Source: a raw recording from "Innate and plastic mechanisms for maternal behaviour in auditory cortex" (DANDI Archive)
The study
Pups away from the nest emit ultrasonic distress calls, and virgin females can learn to retrieve them while co-housed with a mother and litter. The authors imaged calcium in excitatory or inhibitory neurons of female auditory cortex while playing tones, pup calls and tempo-morphed calls, to ask how much call sensitivity is innate and how experience and oxytocin shape it.

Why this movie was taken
It is one of many recordings, from a series following mouse NV54 (C57BL/6) from baseline through co-housing; nobody chose it for what it shows. Here she is a pup-naive virgin, before co-housing. Pup calls with changed inter-syllable intervals were played (the session name includes 71b, listed as a prototypical call); sound times are not stored. In vivo two-photon imaging, one grey panel: excitatory neurons carry a calcium indicator (type not stated) and brighten as calcium rises with firing. Excerpt of raw frames 746-979 of 1220, 232 frames about 0.256 s apart, 0-59.14 s. A 3-frame running mean (0.8 s) and 0.9 px smoothing blur brief or fine events. Fixed contrast; no motion or bleaching correction; scale unknown; view may be rotated or mirrored.

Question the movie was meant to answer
Do excitatory neurons in a naive female's auditory cortex change in brightness while tempo-morphed pup calls are played, and if so which cells, when and how strongly?

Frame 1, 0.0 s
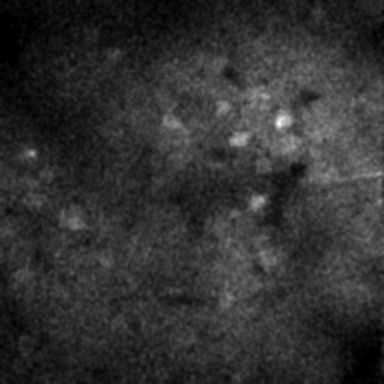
Excitatory neurons of the auditory cortex, probably pyramidal cells of the superficial layers, are held here in a living virgin female that has not yet been housed with pups. Sound reaches them mainly through the auditory thalamus and through recurrent cortical input, while local inhibitory neurons, unlabelled here, limit how long and how strongly they fire. Each spike opens voltage-gated calcium channels, and the indicator brightens as it binds the incoming calcium, then dims over a second or so as pumps clear it. The playback stretches or compresses the gaps between pup-call syllables, testing whether this circuit already favours the natural rhythm before maternal experience and oxytocin reshape it.

At this moment only a few somata stand out from the neuropil, the haze of labelled dendrites and axons: one strongly bright cell, a handful of moderate neighbours, and a few dimmer cells across the field. A thin, straight neurite runs in at one edge, and dark gaps, probably blood vessels that exclude or shadow the indicator, separate the tissue. The brightest cell may be firing, or may simply hold more indicator or resting calcium; one frame cannot tell. Most neurons are probably near rest, as sparse firing is typical of this cortex.

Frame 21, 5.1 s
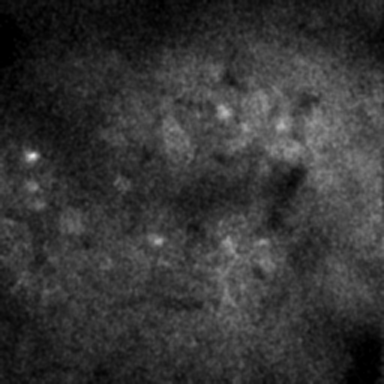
Activity appears in small, different sets of excitatory neurons rather than rising across the population. The cell that began brightest and two others, one nearby and one beside the vessel-like gap, stay bright to about 0.8-1.0 s and then dim together over the next second or two, while the edge neurite disappears. Calcium clearance after firing would look like this, but separate cells and a neurite fading in step also fit tissue slipping out of focus, so whether the first cell was firing stays open.

By 2.6 s an upper-central soma and two cells at the far edge have brightened. The edge pair peaks near 3.3 s, and one of them stays bright while its partner halves within a second; unequal decays in adjacent cells favour separate calcium events over a common optical change. A short streak beside the upper-central soma lights at 3.1-3.6 s, probably calcium in an axon or dendrite. A small spot, a soma or process, flares at 4.1-4.6 s and is already fading.

Staggered onsets could reflect different call tuning or spontaneous firing; without sound times, neither can be assigned. The fresh texture below the central gap at 5.1 s may partly be a shift in focus.

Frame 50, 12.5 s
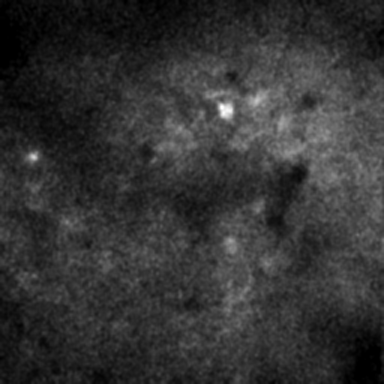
One excitatory neuron below the central gap fires hard, probably a burst of spikes. Its soma is faint at 6.4 s but at the display ceiling by 7.2 s, with a process leaving its lower side and fine neurites beyond, brightest near 7.4 s. Calcium in the process suggests that spikes back-propagated into a dendrite and opened channels there. The process fades first, while the soma dims through 8.7 and 10.0 s and nears its starting level only by 12.5 s. That is slower than the "second or so" I first gave, as expected if a large calcium load takes longer to clear or some firing continues.

A soma cut off by the opposite edge of the field rises at 6.7 s, peaks near 7.4 s and decays with it, so the two may share an input or be connected. Most neighbours stay dim, so the event is selective.

Activity then moves above the gap: one soma brightens at 11.3 s, and the upper-central cell active earlier brightens strongly by 12.5 s, when the short streak beside it lights again. These cells may prefer different calls or fire spontaneously.

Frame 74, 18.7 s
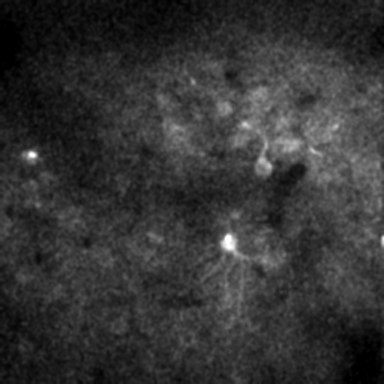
The excitatory neuron below the central gap fires a second strong event, about 12 s after its first. It shows no renewed rise through 18.2 s, then by 18.7 s its soma is among the brightest and several thin processes fan from its lower side, probably dendrites invaded by back-propagating spikes. The soma cut off by the opposite edge lights again in step with it, as it did in the first event, which makes a shared input or a connection likelier than coincidence. In the same half second a ring-shaped soma beside the gap lights up with its curved process, along with a short neurite nearby. The ring probably reflects indicator excluded from the nucleus. These near-synchronous onsets suggest shared drive, perhaps a call, but a spontaneous network event could do the same.

Earlier, the upper-central cell fades over several seconds. The cell near the first bright one flares at 13.3 s with a process and is mostly dim by 14.6-15.1 s, suggesting fewer spikes. One far-edge cell climbs steeply from 12.3 s to a peak near 13.8 s, falls by about half, then rises again at 16.6-17.2 s and near 18.4 s, so it fires repeatedly rather than simply resting bright. Most neurons remain quiet.

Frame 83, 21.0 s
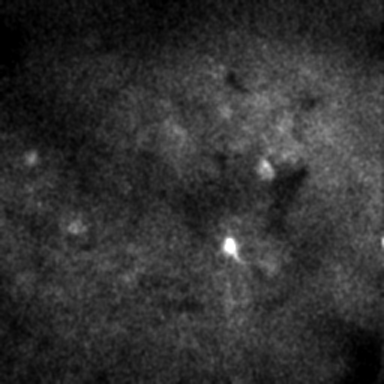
The two excitatory neurons flanking the gap keep building calcium after their near-synchronous onset, then part ways. Both somata brighten through 18.9 s. The upper one levels off from about 19.5 to 20.0 s and the lower one is clipped at the display ceiling, more consistent with a burst or continued spiking than a single spike. The upper cell and its curved process then lose about a third of their brightness within half a second, near 20.2-20.7 s, just as the tissue slips, and the soma holds steady to 21.0 s. Much of that drop is therefore probably optical, on top of any clearance. The lower soma stays intensely bright at 21.0 s, suggesting a larger calcium load or further spikes, and the soma at the opposite edge stays raised with it.

The lower cell's fanned dendrites are clearest at about 19.2 s and mostly gone by 20.0 s, before the tissue slips. Thin processes usually clear calcium faster than somata because they have more membrane per volume, though clipping hides when the soma itself began to decline.

The far-edge cell bright at 18.7 s fades throughout, while another soma on that side emerges faintly by 20.5 s, through weak activity or the focus change. Recruitment remains sparse.

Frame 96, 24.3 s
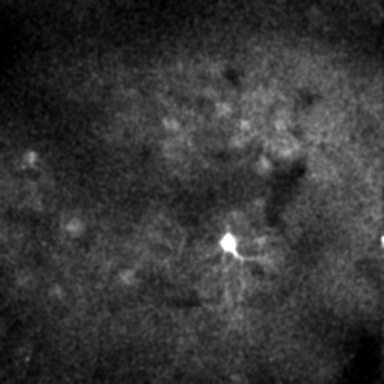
The excitatory neuron below the gap fires again before its last calcium load has cleared. Its soma dims from 21.0 to 23.3 s, probably because spiking slowed and pumps caught up, then rebrightens sharply by 23.8 s. By 24.3 s a bent process and several fine ones stand out below it, as expected if spikes back-propagate into its dendrites. This comes only about 5 s after its previous onset, against about 12 s before, so its firing is not evenly spaced. The soma cut off by the opposite edge fades and then rises again with it, for the third time.

The soma above the gap keeps fading and does not join in. Its earlier near-synchrony with the lower cell is therefore not a fixed coupling, unlike that of the edge soma, though shared input on that occasion remains possible. Its curved process reappears at 21.5-22.5 s while the soma dims, supporting the idea that a focus shift had hidden it.

A far-edge soma, the one active earlier, brightens modestly from 21.5 to 22.5 s, then weakens, and a short neurite above the gap flares at about 21.5-22.0 s. Recruitment stays sparse, and a call-evoked cause remains untestable.

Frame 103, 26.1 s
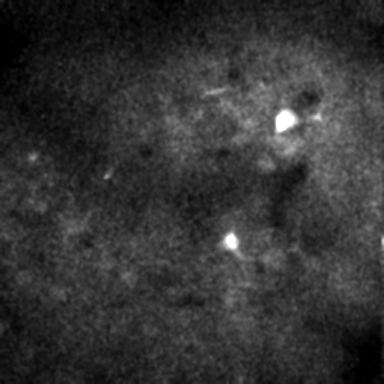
Firing passes to an excitatory neuron above the gap, the same cell that stood out at the start, while the lower cell winds down. Its soma is barely above the neuropil at 24.6 s, brightens clearly by 24.8 s and is at the display ceiling by 25.1-25.3 s, staying so through 26.1 s. That climb takes only about half a second, no longer than the running mean itself would impose, so a burst began abruptly; the plateau suggests continued spiking, although clipping hides its course. A soma almost touching it stays near its earlier level, so activation is cell-specific rather than shared by adjacent neurons.

A small neighbouring structure leads slightly, flaring at 24.6-25.1 s and fading by 25.9 s. A short process on the upper cell's other side lights as the soma fills with calcium. Farther above, the streak that lit at 3.3 and 12.3 s lights again at 25.6-26.1 s, this time without the upper-central soma, so it may not belong to that cell.

The lower cell's dendrites fade before its soma, again fitting faster clearance in thin processes, though slight focus drift could add. Its onset precedes the upper cell's by about 1 s; whether both follow calls remains unknown.

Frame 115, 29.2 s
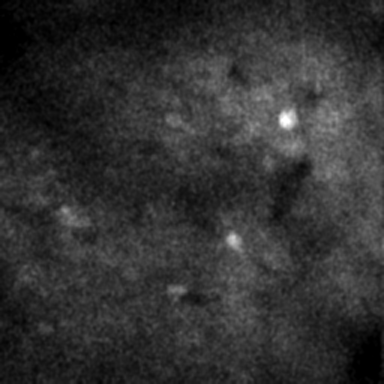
A third excitatory neuron, on the far side of the field from the two active cells, takes its turn while both of them run down. It is indistinct from neuropil at 26.6 s, lights by 27.1 s with a thin process descending from it, is strongest around 27.6 s and is mostly faded by 29.2 s, process included. This short event probably reflects a brief burst, with spikes invading a dendrite.

The upper soma stays at the display ceiling until 28.2 s, over two seconds, then drops by 28.7 s. Clipping hides whether it kept spiking or was only clearing a large load. The lower soma dims at 26.6 s, recovers slightly at 27.1-27.6 s, perhaps from a few more spikes, then declines. Because both somata weaken together at 28.7 s as the upper one's outline rounds, a focus shift probably exaggerates the drop.

A short structure beside the lower vessel-like gap emerges by 28.7-29.2 s, either active or newly in focus. Most neurons stay quiet.

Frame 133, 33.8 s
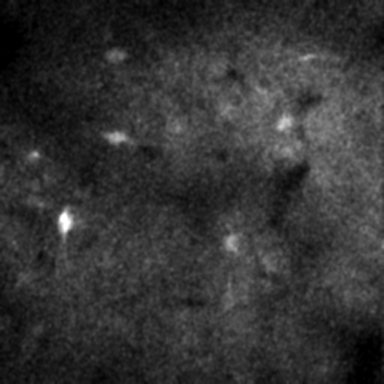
The far-side excitatory neuron, probably the one that fired briefly at 27 s, now fires much harder as the two cells flanking the gap wind down. Its soma begins to brighten by 29.7-30.0 s and is at the display ceiling by 31.2-31.5 s, with a tapering process below it that lights from 30.7 s and is strongest near 31.2 s. The process then fades almost completely by 33.3 s, when the soma also dips. Both are rising again at 33.8 s, so a first burst has probably ended and a second is starting; the tissue moves slightly, but the lower gap cell does not brighten with them. The dim body touching the neuron does not brighten alongside.

The upper gap cell fades steadily from 30.7 s, consistent with calcium clearance. The lower one falls to a minimum near 32.3-32.5 s, then recovers slightly with a faint process below, through a few spikes or refocusing.

Two other somata appear by 30.7 s and then hold or fade slowly while the structure beside the lower gap disappears, so a focus change probably contributes. A neurite near the upper edge lights by 33.0 s, and the far-edge soma that fired repeatedly earlier strengthens modestly at 33.8 s.

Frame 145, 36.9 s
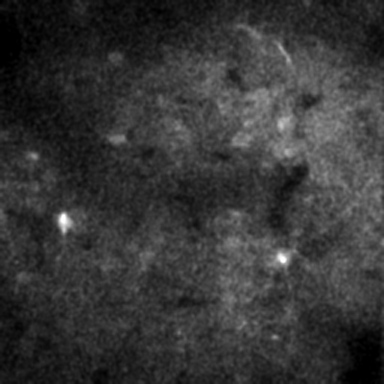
A different excitatory neuron below the gap, next to the lower cell tracked so far, takes over while that cell runs down. It begins to rise from a dim body at 34.8 s, is bright by 35.8 s and stays so through 36.9 s, with a fine process descending from it at 35.8-36.4 s. The climb over more than a second suggests several spikes or a train, probably invading a dendrite. The lower cell fades into the neuropil from 34.3 s without joining, so even close neighbours fire separately.

The far-side neuron completes its second rise: soma and descending process are brightest again at 34.3-34.8 s, as a fresh burst would make them, although clipping hides the soma's true peak. The process then fades by 35.6 s while the soma slowly shrinks from the display ceiling, consistent with slowing spikes and calcium clearance.

The neurite seen near the upper edge is gone by 34.3 s; a longer, arching one appears there at 35.8 s and persists, and branched processes show near the opposite edge at 36.4 s. These may be active dendrites or axons, but the gap's edges sharpen and two quiet somata dim over the same seconds, so a focus shift probably contributes.

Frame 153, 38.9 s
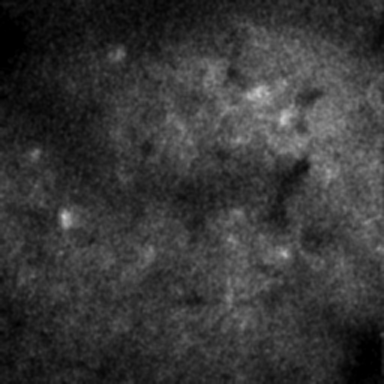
Both active excitatory neurons run down together, and no other cell fires as strongly. The neuron below the gap dims from 37.1 s and stands only modestly above the neuropil by 38.7 s, so its burst has probably ended and pumps are clearing the calcium. A thin process rising from beside it toward the gap shows at 37.6-37.9 s, then fades; it may be its dendrite, but the link is not traceable. The far-side neuron falls from the display ceiling more gradually and keeps an elevated soma at 38.9 s, consistent with a larger load or a few late spikes.

The arching neurite is almost gone by 37.9 s, a quiet soma disappears by 38.1 s, and the whole field shifts slightly, so tissue movement through focus probably exaggerates these losses. It may also explain the patch emerging beside the gap from 38.1 s and the soma farther above brightening by 38.7 s, though weak firing could do the same. Neither can be tied to a call.

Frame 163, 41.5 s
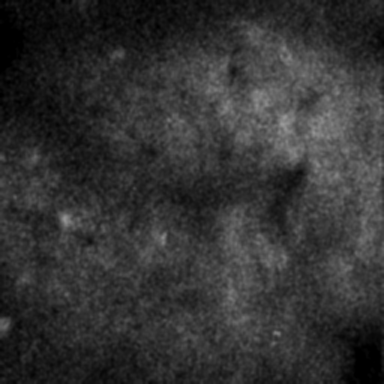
Calcium rises in a set of fine processes above the gap without any soma there firing strongly. One spot shows at 39.7 s, then several separate segments are lit by 40.2 s, hold to 40.7 s, fade by 41.0 s and are gone by 41.5 s. Nearby somata and vessel-like gaps keep much the same outline as the segments light, so calcium entry is likelier than refocusing. Their shared timing could mean branches of one dendritic or axonal arbor with its soma out of plane. However, the longest streak and a spot below it already lit at 3.3 and 25.6-26.1 s without the others, and a hooked segment lit without the streak near 19 s. The set may therefore hold at least two processes that happen to be active together, or one arbor cut differently at each depth.

A neuron at the far edge of the field rises from about 39.4 s, is bright from 40.2 to 41.0 s and dims by 41.5 s; a thin process pointing toward it shows clearest at 40.2 s. Its overlap with the segments could reflect shared input or coincidence.

The far-side neuron and the two somata above the gap run down, consistent with calcium clearance, but structure softens across the field from 41.0 s, so a focus shift probably exaggerates the late losses.

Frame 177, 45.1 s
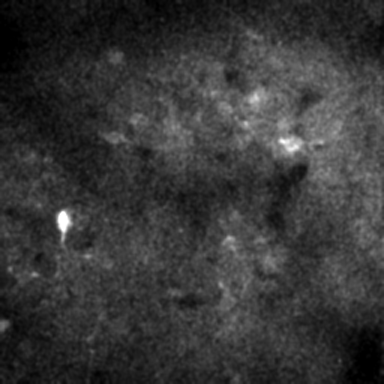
The far-side excitatory neuron fires hard again, about 14 s after its last strong event began, and a neuron bordering the upper edge of the gap joins it. The far-side soma is dim at 43.8 s, then by 44.5 s is intense with its descending process lit, and sits at the display ceiling at 45.1 s. This fast rise suggests a burst that invades the dendrite. Its slight sharpening at 42.0-42.8 s is probably refocusing.

The gap-edge soma, the one that stayed quiet beside the upper cell at 25 s, brightens moderately by 44.5 s and strongly by 45.1 s, when a short process shows beside it. Onsets within about a second in such distant cells could reflect shared input, perhaps a call, or coincidence. A soma farther above the gap leads, brightening by 43.3 s and easing from 44.5 s.

From 44.0 to 45.1 s the neuropil also brightens in every quarter of the field, by about 10-20%, and many fine processes show at once. Weak shared input to many axons and dendrites could do this. But it follows a slip of the tissue near 43.3 s, the vessel-like gap brightens too, and quiet bodies sharpen with it, so refocusing is at least as likely.

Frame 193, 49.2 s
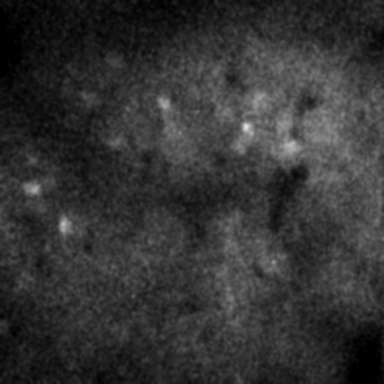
The far-side excitatory neuron clears its calcium after a shorter event than its previous one, while other single cells take over. Its soma sits at the display ceiling for little more than a second, to about 45.8 s, instead of some five seconds with a dip as before, so it probably fired fewer spikes. It then dims gradually to 49.2 s, its descending process gone by about 47 s, well ahead of the soma. The gap-edge neuron stays bright through 46.3 s and falls by about a third by 47.4 s. The whole field softens then, so a focus shift probably exaggerates that loss.

A compact soma or process above the gap strengthens by 45.8 s, blurs at 47.1 s, then is bright again from 47.9 s, so its dip may be optical. Farther along, a structure brightens by 48.4 s and persists. A soma beyond the far-side neuron, the shorter-lived member of the edge pair at 3.3 s, reappears only at 48.9-49.2 s while the far-side neuron still dims, so a fresh burst is likelier than refocusing. A short neurite below the gap lights at 47.9-48.4 s without a traceable soma. Recruitment remains sparse and staggered, with no sign of a shared response.

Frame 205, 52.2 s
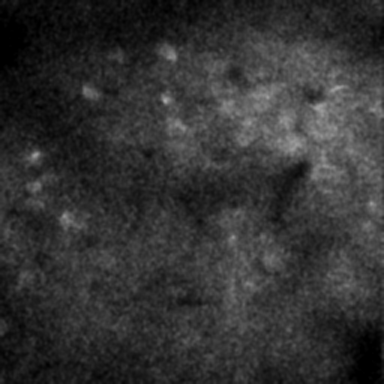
The neuron that appeared beyond the far-side cell fires a brief burst, and weaker activity then moves to other single cells. It becomes the brightest soma by 49.7 s, roughly halves by 50.4 s and is a faint remnant by 52.2 s. The far-side neuron only continues its slow decline, so this rise supports a fresh, cell-specific burst rather than refocusing. Its partner in the edge pair, the cell that fired repeatedly in the first 20 s, emerges by 50.7 s and then holds at a modest level to 52.2 s, probably with few spikes. The pair thus overlap again, but with onsets more than a second apart and in the opposite order of strength from 3.3 s.

Above the gap, the compact soma or process fades from 50.2 s and merges with the neuropil by 51.7 s, consistent with calcium clearance. The structure farther along peaks at 49.7 s, when a slanting process lights beside it, then shrinks to a small spot. Nearer the upper edge, one soma appears by 50.2 s and persists, and another brightens by 51.7 s. An arching neurite near a vessel-like space shows only at 52.2 s. The gaps change outline by then, so a focus shift may help reveal it. Recruitment stays staggered, with no population-wide response.

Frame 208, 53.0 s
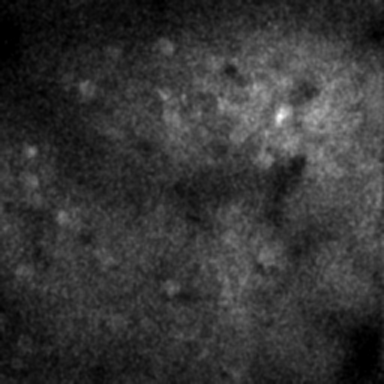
The tissue begins to slide under the focal plane, and one excitatory neuron above the gap comes up as it does. This is the cell that was brightest at the start and fired hard at 25-28 s. Its compact body is only a faint patch in the neuropil at 52.2 s, brightens slightly by 52.5 s, stands out by 52.7 s and is the brightest object in view at 53.0 s, still rising. A fresh burst could do this, and the neuropil around it brightens less. But the view slides over the same half second, and the ring-shaped soma at the gap's upper edge, active with the lower cell at 18.7 s, emerges in step with it. Refocusing is therefore at least as likely as calcium entry, and the two cannot be separated here.

Meanwhile, the somata near the upper edge and those around the far-side neuron soften and dim together as the vessel-like spaces change outline. Their loss is therefore probably mostly focus. The arching neurite is gone by 52.7 s, consistent with the focus shift suspected earlier, although a brief calcium event remains possible. A faint body emerging beside the lower gap is equally ambiguous.

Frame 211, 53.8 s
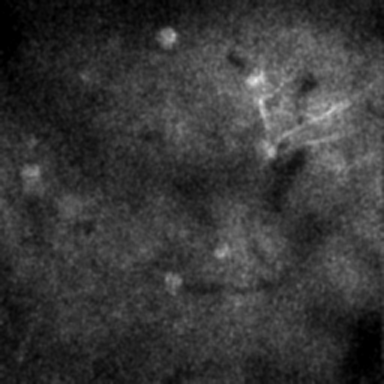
The tissue slides by about one soma width, and the ring-shaped excitatory neuron at the gap's upper edge, the lower cell's partner at 18.7 s, comes fully into view with what is probably part of its dendritic tree. Its soma reaches a moderate level by 53.3 s and gains nothing more. By 53.5 s one process rises from it, where its curved process lay before, toward a second soma, and two more slant away on the other side. All are clearer at 53.8 s, when the second soma is brighter too. Back-propagating spikes could be filling these branches with calcium, but the soma is not intense, and the continuity of the slanting pair with it is not certain.

Vessel-like spaces move with the tissue over the same half second, one extending below the gap, while a soma near the upper edge and one at the far edge sharpen. Refocusing therefore probably explains much of this apparent recruitment.

The neuron bright at 53.0 s holds to 53.3 s, is faint by 53.5 s and gone by 53.8 s. That is far faster than its own slow fade after 28 s, so it has left the focal plane rather than cleared its calcium.

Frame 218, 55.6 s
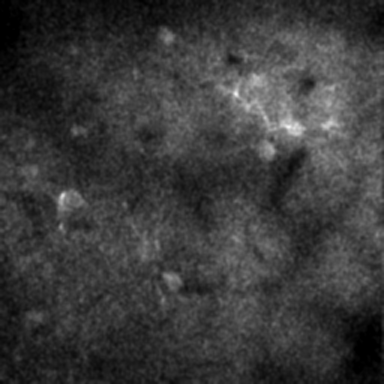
The tissue stays displaced by about a soma width, and two excitatory neurons known from earlier begin to brighten within this new view. One is the patchy body beside the ring-shaped gap-edge soma: it lies where the neuron bordering the gap fired at 44.5-46.3 s, emerges from 55.0 s and is clear by 55.6 s. The other is the far-side neuron, which rises from 54.8 s together with a spot on its descending process. By 55.6 s its bright flank lies against a ring-shaped outline, which is the dim body that always touches it, its nucleus excluding indicator. The sideways displacement is nearly constant meanwhile, which favours calcium entry, although a change in depth cannot be excluded. The ring-shaped gap-edge soma becomes rounder, peaks near 54.8 s and then dims slightly.

Above the gap, neurites change too: the two slanting processes break up by 54.0-54.3 s, the second soma fades by 54.8 s as a bright point with a short process appears beside it, and by 55.6 s a process runs from that point toward the patchy body. Successive depths of several cells or brief calcium events could both look like this. A compact soma below the gap vanishes over the same seconds, so depth is still drifting somewhat.

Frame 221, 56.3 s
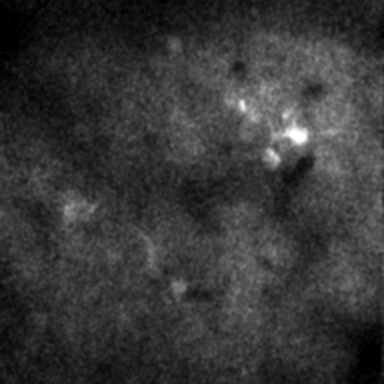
The patchy body beside the ring-shaped soma is now clearly an excitatory neuron in a strong calcium transient, and it is the same gap-edge neuron that fired with the far-side cell at 45 s. It brightens steadily from 55.6 s, gathers into a compact soma and reaches the display ceiling by 56.1-56.3 s, with short processes on its upper side and toward the ring-shaped soma; the upper ones are probably proximal dendrites. A burst or train of spikes is likely, though the running mean stretches the climb and clipping hides its peak.

The tissue is sliding back toward its earlier position: vessel-like spaces move together and the long rising process breaks up by 56.1 s. Refocusing may therefore bring more of the active cell into view. But its rise began before the return, and its gain is much larger than its neighbours', which favours real calcium entry. The ring-shaped soma brightens more modestly and becomes lobed, and the bright point farther along sharpens; either could be weak activity or focus.

Across the field, the far-side neuron fades while the dim body touching it stays visible, so its brief rise has ended or it has slipped out of the plane. No population-wide response accompanies the strong event.

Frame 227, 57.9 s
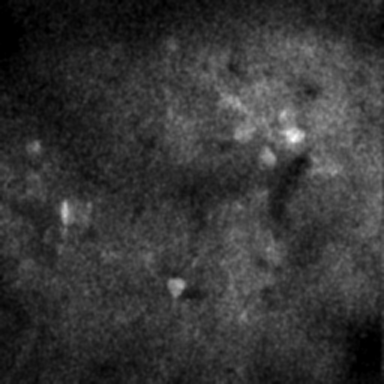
The gap-edge excitatory neuron holds its high calcium while cells lost in the slide come back. Its soma stays at the display ceiling to about 57.1 s, then dims by 57.3-57.6 s. The ring-shaped soma beside it and the far-side neuron dim over the same half second as the tissue slips again, so this loss is probably mostly optical and says little yet about clearance. The thin curved process at 56.6-56.8 s lies where the ring-shaped neuron's own process lay at 19-20 s. It is therefore likelier to be that cell's dendrite than the strongly active neuron's.

Across the field, the elongated body is the far-side neuron again: it climbs from 56.3 s to a peak near 57.1 s with its descending process lit, to over twice its level before the tissue slid. A real event there is therefore likely, with refocusing added. A short process beside it shows at the same time. The small spot farther out at 57.1-57.3 s is the repeatedly active far-edge cell, which only regains the level it had at 52 s, so refocusing is enough. A triangular, pyramidal-looking soma by the lower vessel-like gap sharpens by 56.8 s and strengthens slightly to 57.9 s, probably also through focus.

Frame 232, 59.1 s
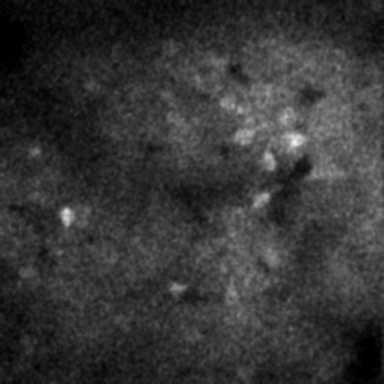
The gap-edge excitatory neuron begins to clear its calcium only at the end. It brightens again at 58.1 s, but the ring-shaped soma and the far-side neuron recover with it as the tissue slides back, so this is probably optical rather than late spikes. From 58.6 to 59.1 s it dims while the view is nearly still, which fits clearance. The far-side neuron fills out into an oval soma and stays raised, consistent with a lingering calcium load.

Another soma emerges beside the vessel-like gap by 58.6-58.9 s and is distinct by 59.1 s. It lies where one of the three bright cells stood at 0 s. The cell that was brightest then and its neighbour are visible again too, with a thin neurite near the same edge. Cells and neurite returning together suggest that the opening plane is being revisited. That makes focus a likely part of their first dimming, and refocusing likelier here than fresh firing.

Over this minute, a small number of neurons fired in sparse, mostly staggered events, several strong enough to reach the display ceiling and several repeated. No clear population-wide response appeared among the somata, and without sound times none can be assigned to a call.

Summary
Excitatory neurons of this naive auditory cortex receive thalamic and recurrent cortical input. Spikes admit calcium, which the indicator reports until pumps clear it.

Activity was sparse and recurred in a few cells. The neuron below the gap fired strongly from 6.7, 18.4 and 23.6 s with its dendrites lit, and a soma cut off by the field's edge rose with it each time. A ring-shaped neuron above the gap joined only at 18.4-20 s. The cell brightest at 0 s fired hard at 25-28 s. A far-edge cell fired near 3.3, 13.8 and 17-18.5 s. The far-side neuron fired briefly near 27 s, in two bursts at about 31 and 34 s, again at 44.5-45.6 s and probably near 57 s. The gap-edge neuron fired at 44.5-46.3 and 55.3-58 s. A close neighbour of the lower cell fired at 35.8-36.9 s.

From 52.5 s the tissue slid by about a soma width, and most of it had returned by 57 s. Several late "new" cells are earlier ones coming back into focus, and the shared dimming after 1 s was probably partly focus too.

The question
Partly. Some excitatory neurons clearly change brightness: the lower cell, the far-side cell, the first bright cell, the gap-edge neuron and the far-edge cell, at the times above. Most others stay dim or change no more than focus could explain. The strongest events go from near neuropil level to the display ceiling, so their true size is hidden; uncorrected movement makes weaker changes unreliable. Dim cells need not be silent: in other cortex, typical population imaging detects only a minority of one- and two-spike events (PMC8060029). No somatic response spread across the population. The neuropil rose about 10-20% field-wide at 44.0-45.1 s, but just after a tissue slip, so shared input and refocusing cannot be separated. Without sound times, no event can be tied to a call, and tempo preference cannot be judged. Innate sensitivity is not answered.

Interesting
1. The lower cell's onsets are about 12 and 5 s apart, and the edge soma follows all three (r = 0.83). It follows the lower cell in another baseline recording of this mouse as well (r = 0.87), while the ring-shaped cell joined once only. They could share input, be connected, or both prefer one call. The correlation is solid, the cause unknown; the edge soma is cut off, and no comparable edge signal accompanies the upper-central cell in the same columns, so a scanning echo is unlikely. Moving the field to include it whole and aligning events to sound times would test this.

2. Processes brighten with the lower and far-side somata and fade while the somata stay bright (19.2-20.0, 24.3-25.1, 31.2-33.3, 34.6-35.6 s). This fits back-propagating spikes and faster clearance in thin dendrites. I am moderately sure; clipping hides when the somata began to decline, and thin processes leave focus easily. Faster, unclipped volumetric imaging would test it.

3. Fine segments above the gap light together at 39.7-41.0 s without a strongly active soma in view, yet one streak also lit at 3.3, 12.3 and 26 s and a hooked segment without it near 19 s. They may be two or more processes with separate parents, or one arbor cut at different depths. I have low confidence in either. Sparse labelling with volumetric imaging could trace them.

